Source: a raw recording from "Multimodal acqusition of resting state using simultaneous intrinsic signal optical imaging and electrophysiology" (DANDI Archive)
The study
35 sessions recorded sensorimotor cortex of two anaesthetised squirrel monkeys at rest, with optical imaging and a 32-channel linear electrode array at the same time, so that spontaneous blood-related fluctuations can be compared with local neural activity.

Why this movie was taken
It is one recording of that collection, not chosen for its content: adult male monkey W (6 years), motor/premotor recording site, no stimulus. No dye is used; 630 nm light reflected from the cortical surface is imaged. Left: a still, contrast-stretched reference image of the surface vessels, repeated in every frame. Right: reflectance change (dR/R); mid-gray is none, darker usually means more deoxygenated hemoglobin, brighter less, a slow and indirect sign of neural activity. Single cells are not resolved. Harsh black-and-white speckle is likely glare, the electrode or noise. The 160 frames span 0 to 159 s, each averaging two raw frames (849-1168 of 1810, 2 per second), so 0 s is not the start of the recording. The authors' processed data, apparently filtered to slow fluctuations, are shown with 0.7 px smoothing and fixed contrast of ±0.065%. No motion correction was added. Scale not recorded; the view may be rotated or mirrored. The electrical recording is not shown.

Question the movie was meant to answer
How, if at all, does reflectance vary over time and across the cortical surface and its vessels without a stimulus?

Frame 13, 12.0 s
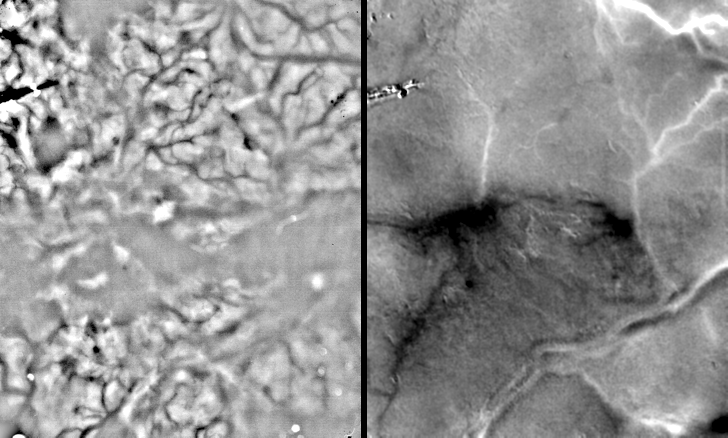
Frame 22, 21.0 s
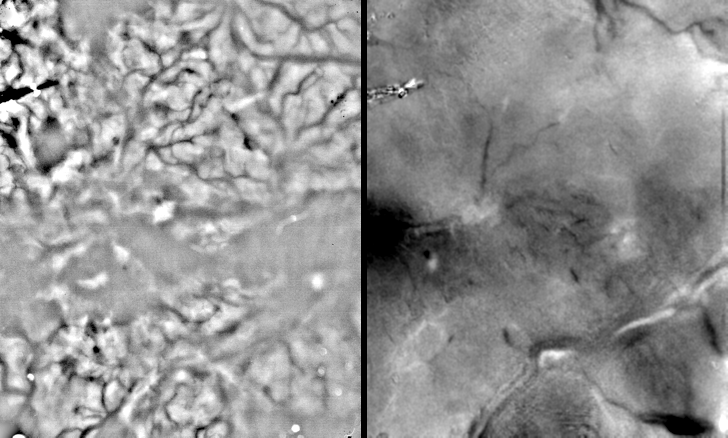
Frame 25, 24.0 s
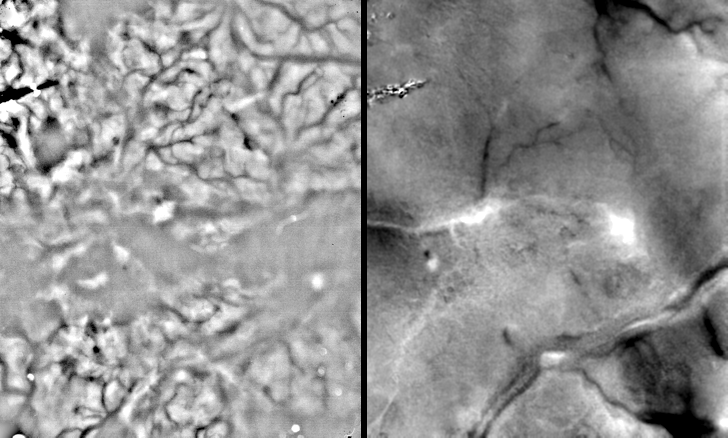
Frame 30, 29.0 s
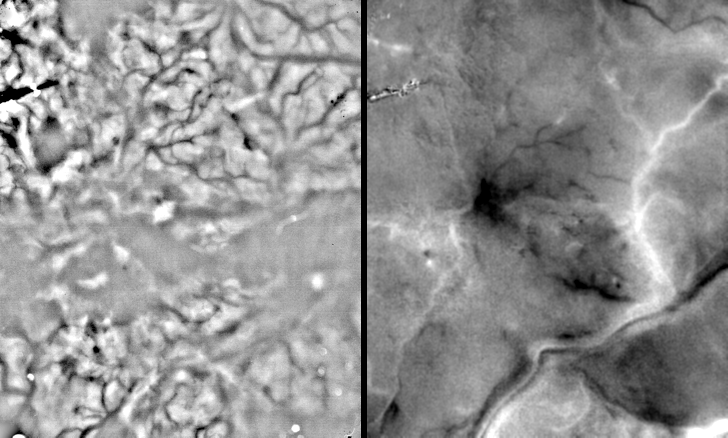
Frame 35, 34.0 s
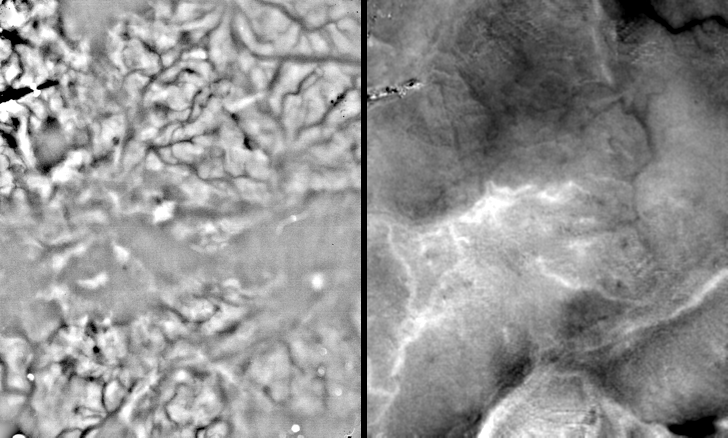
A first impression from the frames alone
A similar three-stage sequence of spatial patterns appears three times, at irregular intervals. Seen: stage A has a dark mid-field patch with lighter tissue above and a bright side branch (12-18, 77-82, 129-131 s). Stage B has a bright outer limb of the branching vessel, residual dark converging or border vessels, dark arcade branches and dark tissue across the large vessel (27-31, 86-91, 135-136 s). Stage C has a bright mid-field region, with trunk or converging branches bright, and dark uppermost vessels (34-40, 95-96, 140-141 s). B leads to C in roughly 5 s each time, while A to B varies and the first pass includes an extra bright phase at the junction near 24 s. The notes stress irregular single-patch timing, but the order across patches looks more reproducible than any one period. Established: quasi-periodic spatiotemporal patterns are known in resting-state fMRI. Inference: the field may move through a preferred sequence of vascular states. Three passes chosen by eye are weak evidence.

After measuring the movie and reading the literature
Slow blood pattern turns over in one direction
In one resting recording of monkey cortex, a slow bright-dark blood pattern went through the same order three times, about a minute apart, but a repeated three-stage sequence was no better than chance; only a preferred direction of change stood out, and only in this one clip of six.

The test the reader named comes out against the strong claim in this clip. As a discrete repeated sequence, A-B-C does not exceed surrogates with the same spectrum and approximate spatial covariance, at fixed length (p 0.10-0.37) or with flexible delays, where 20-53% of surrogates contain something as good. The test finds a full-strength injected sequence but misses a half-strength one. The full recording and the electrode could not be tested here.

What is seen is narrower. In one clip, three of three passes show a dark middle with a bright upper field (A), a bright vessel limb with dark arcades (B), then a bright middle (C), and templates from two passes find the third in that order. C is mostly A with its sign reversed, and B reversed appears before each A, so these are phases of a swing more than three states. Passes are 56-58 s apart by A, not clearly irregular; C-like frames also occur outside the order.

A gentler property survives: a preferred direction of turnover. Early planes predict later direction (p=0.003), six of eight splits agree at p<=0.025, though these overlap, and two late-to-early splits do not reach significance. Lagged covariance is asymmetric. The effect lies above 0.022 Hz and is not shown for the near-minute swing itself, so I withdraw a single rotating one-minute mode. None of five other clips shows it, but injected rotation was often missed there (16 of 30 even at half the variance), so this absence says little. A same-field comparison could not be validated.

Processing matters. The movie is a band-limited 160 s excerpt averaged in pairs, and each frame averages to zero. That can create bright-dark opposition and slow near-periodic swings. It would not obviously set a direction, but only unprocessed data could show that.

The best account is ordinary: vessel-weighted slow haemodynamic fluctuations with consistent lags across the field. The vessel maps support a vascular carrier; the cause and any neural drive are untested. Chance alignment over three passes is a serious rival.

No source paper was found. The nearest opened paper shows phase-graded slow oscillations in human cortex (PMC6099526); travelling vasomotion is known in rat (PMC12715225). What is left as new is a single, unreplicated squirrel monkey case.

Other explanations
(1) Chance ordering of band-limited, spatially correlated noise, with passes picked by eye. For: discrete-sequence scores within surrogates, 0 of 5 other clips, three passes only. Against: direction and lag asymmetry in this clip (p=0.003 and 0.002; about 0.02 for the former if corrected for six clips). Probability 0.35; it is the leading account of the discrete three-stage claim.
(2) Genuine quasi-periodic neural-haemodynamic sequence, as in fMRI. For: order kept in 3 of 3 passes. Against: no repeat above surrogates; electrode data not available. Probability 0.06.
(3) Processing: per-frame near-zero mean forces bright-dark opposition, and filtering favours slow swings. It can produce much of A-versus-C opposition and the near-minute spacing; it would not obviously fix a direction (inference; raw data not available to test). Probability as sole cause 0.06.
(4) Brain or vessel movement: paired edges along the large vessel, but 78% of variance is spatially broad. Probability as main cause 0.03.

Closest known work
Nearest: PMC6099526 (opened by passages): exposed human cortex, haemodynamic oscillations at 0.044-0.12 Hz and above with continuous phase variation of seconds up to about 15 s within a region. Same: spatial phase progression in primate cortex at overlapping frequencies. Differs: human patients, local regions; no repeated three-stage sequence in the passages read. Left as new: only the case (squirrel monkey, field-wide, no stimulus).
PMC12715225 (opened by passages): anaesthetised rat, optical imaging with electrodes; slow vasomotion as a travelling wave along surface arteries near 0.1 Hz, lags about 1-3 s. Differs: species, faster rhythm, shorter lags.
PMC12159494 (opened by passages): rat ultrasound, travelling vasomotor waves near 0.1 Hz after induced inflammation.
PMC4034045 (opened by passages): reviews quasi-periodic patterns in rat and human fMRI and their tie to infraslow potentials.
PMC12290871 (opened by passages): rat fMRI; says most earlier studies used global-signal regression, making one pattern primary, relevant to the zero-mean frames here.
PMC12776408: not opened, abstract only.

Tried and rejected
Single rotating mode of about one minute: my first best explanation, dropped because the direction effect is absent below 0.022 Hz (p=0.20). Fixed-length matching and flexible-delay scoring: not clearly above surrogates. Complex-PCA dominance: p=0.29. Vessel lags from hand-placed sites: weak or ambiguous (upper vessel leads the fork by 13 s, r=0.49; lower trunk r=0.25), so no speed is claimed. Rotation test with the reader's own pass-1 stages gave p=0.001 but is biased by selection; a check replaces it. Template transfer to other movies: weak, the different-monkey control matched at r=0.67. Absence in other clips: weak, injected rotation often missed. Surrogates with independent component phases preserve spatial covariance only approximately. One script failed and was rerun.

